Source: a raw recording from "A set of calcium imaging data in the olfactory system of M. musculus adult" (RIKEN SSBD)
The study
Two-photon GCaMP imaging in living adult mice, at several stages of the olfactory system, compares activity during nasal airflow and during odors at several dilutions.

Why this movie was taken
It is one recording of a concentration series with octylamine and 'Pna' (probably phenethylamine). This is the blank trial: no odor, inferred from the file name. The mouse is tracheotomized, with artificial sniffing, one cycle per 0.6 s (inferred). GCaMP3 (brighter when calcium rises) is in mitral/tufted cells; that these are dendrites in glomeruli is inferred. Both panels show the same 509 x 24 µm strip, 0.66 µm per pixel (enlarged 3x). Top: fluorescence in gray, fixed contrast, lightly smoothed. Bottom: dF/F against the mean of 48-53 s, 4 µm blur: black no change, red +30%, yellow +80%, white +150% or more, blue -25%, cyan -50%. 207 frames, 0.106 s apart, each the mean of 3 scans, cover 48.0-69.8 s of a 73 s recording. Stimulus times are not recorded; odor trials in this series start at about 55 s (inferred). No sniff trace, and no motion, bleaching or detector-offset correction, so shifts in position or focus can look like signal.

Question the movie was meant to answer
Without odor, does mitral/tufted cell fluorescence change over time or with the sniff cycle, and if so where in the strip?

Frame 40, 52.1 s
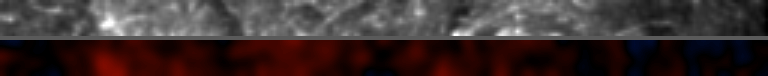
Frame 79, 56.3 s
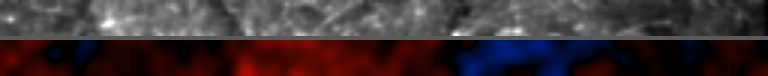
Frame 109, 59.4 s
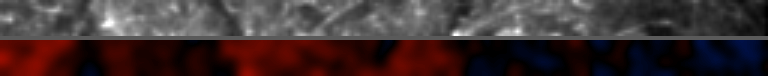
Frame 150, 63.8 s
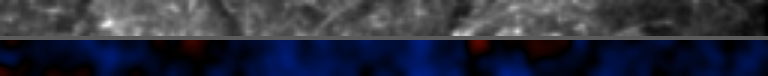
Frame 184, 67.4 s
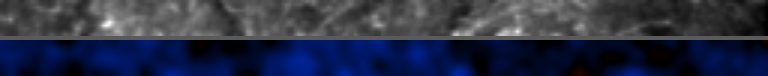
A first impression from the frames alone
A six-second response in a no-odor trial, bracketed by matching far-end transients at about 55.0 and 61.0 s. The near end rides high from about 55 to 61.3 s (visible at 57.9, 58.6, 59.4 and 61.0 s), while the outermost far end gives brief transients of about 20% at 55.0 and 61.0 s. These are the times when odor trials on this strip begin to respond and when their far end gives a late transient. Inference: glomeruli report a change of air stream (flow, pressure or humidity), or trace odor in the line. The far end could be a switch detector and the near end a sustained one. If it occurs in all trials, it would add to the weakest-dilution responses.

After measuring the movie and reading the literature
No-odor trial shows an apparently timed response
In one trial labelled as having no odor, one patch of the mouse smell center stayed brighter for about six seconds and another flashed briefly at the start and end, the same spacing as in four odor trials, so this blank may not have been a neutral stimulus.

What cannot be tested comes first: there is one blank, no second one was available, and no valve, pressure or chemical record exists. So the timing can be examined, but the cause cannot.

In this blank the mitral/tufted signal mostly follows the 0.6 s sniff. Added to it, the left-end region is about 15% brighter from about 55 to 61.3 s. Allowing for a free choice of start and of six regions, it remains the largest effect, with p from below 0.001 to 0.044 depending on how autocorrelated the noise is assumed to be. The right end brightens by 24% for two or three frames at 54.98 and again at 61.01 s, its two highest peaks. These are small, 3-4 robust SD. A middle region, columns 80-145, also rises 7%, less securely.

In 4 of 4 odor movies the first odor response and the far-end transient at its end are 5.92-5.93 s apart, although onset varies from 55.1 to 56.0 s. The blank's far-end peaks have that spacing within a frame. Because peaks ride on the sniff, about 4% of cycle pairs would have it by chance; the agreement with the near end adds weight. I infer that the blank used the same timed window.

The reader's switch-detector idea fares worse. The far end gives a start signal in 0 of 4 odor trials. Odor-driven inhibition might hide it, but this was not tested. In favor of a shared component, the first-cycle rise in the near end and in columns 205-232 exceeds every pre-onset window in 5 of 5 trials, though early odor input could cause it in the odor trials. Against it, columns 30-75 rise at onset in the blank but fall in 4 of 4 odor trials.

Residual odor of the tested amines is unlikely: columns 155-200 lead in 4 of 4 odor trials and do not rise in the blank. Some other smell in the line, a pressure step or humidity remain open. Sniff amplitude is unchanged in columns 30-75 but rises at the near end, so it does not decide.

Processing could not readily create this. Frames average three scans and are lightly smoothed, which can blur events but not time them; the 48-53 s reference sets the zero, not the contrast with both flanks. Only 48-69.8 s of the recording is available. Shifts are at most 0.15 px; slow focus change was not measured.

Odorless air and vacuum switching are known to drive sensory-axon glomeruli (PMC6768483). What is left as new is a mitral/tufted case under fixed sniffing, from one trial.

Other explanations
1. Pressure or flow step at the nose (about 30%). For: transients at both edges; known response type (PMC6768483); first-cycle rises of similar size whatever the odor or dilution in 5 of 5 trials (near +6 to +16%, columns 205-232 +5 to +9%). Against: far-end start signal absent in 4 of 4 odor trials; columns 30-75 rise 9% at the blank's onset but fall 11-18% in 4 of 4 odor trials, so any shared component is not general; slow ramp. Odor-driven inhibition could explain the two differences: untested. In odor trials early odor input or light scattered from columns 155-200 could also cause the first-cycle rise.
2. Humidity or temperature (about 10%). Untested.
3. Trace of the tested amines (included in the chemical reading, about 10%). Against: columns 155-200 respond first in 4 of 4 odor trials (+72 to +90%) and do not rise in the blank (-4.1%, within its own noise). Recording order is unknown.
4. Spontaneous fluctuation (about 13%). For: one trial; far-end peaks small; near-end p reaches 0.044 if noise is strongly autocorrelated; the cycle before onset was unusually low; sniff locking means peak spacings fall on multiples of 0.6 s, so 25 of 595 cycle pairs (4%) are ten cycles apart by chance. Against: near-end and far-end timing agree with each other and with the odor trials.
5. Motion, focus or bleaching (about 2%). Against: shifts at most 0.15 px; drift modeled. Slow axial focus change is not measured directly.

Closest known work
PMC6768483 (passages read): nearest. Mouse sensory-axon glomeruli respond to clean-air delivery and vacuum switching without odor, strongly in ventral glomeruli of the lateral bulb, depending on flow. Same: odorless delivery changes drive some glomeruli and can pass for odor-removal responses. Left as new: the mitral/tufted signal, fixed artificial sniffing, and the time courses (one slow, one brief at both edges), in one trial.
PMC3027679 (passages read): 12 of 45 rat mitral/tufted cells change firing when deodorized airflow is turned on. Differs: whole flow switched, no glomerular map.
PMC3578271 (passages read): OFF and inhibited juxtaglomerular cells at odor end. Differs: odor-driven.
PMC8691435 (passages read): clean-air pulses activate honey bee glomeruli. Other animal.
PMC13116878 (opening of abstract only, a check, not opened): airflow-evoked basal glomerular map in awake mice.

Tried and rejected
Fall in columns 155-200 in the blank: reported in my first draft, dropped after correction. Whole-strip offset-template projection: 54.98 s ranked first for two of four maps, but scores were only 2-3.3 SD and other times came close; not used. Sustained far-end change in the window: +2.2%, p = 0.19, not found; its best scanned window starts near 61.5 s, not 55 s, and is not significant. Altered suction flow: no change in columns 30-75, but near-end amplitude rises, so unresolved. Motion: rejected. A control map at 49.6 s failed and was dropped. Another movie and an eleventh search were refused. First run of the corrected scan stopped on a formatting error and was rerun.

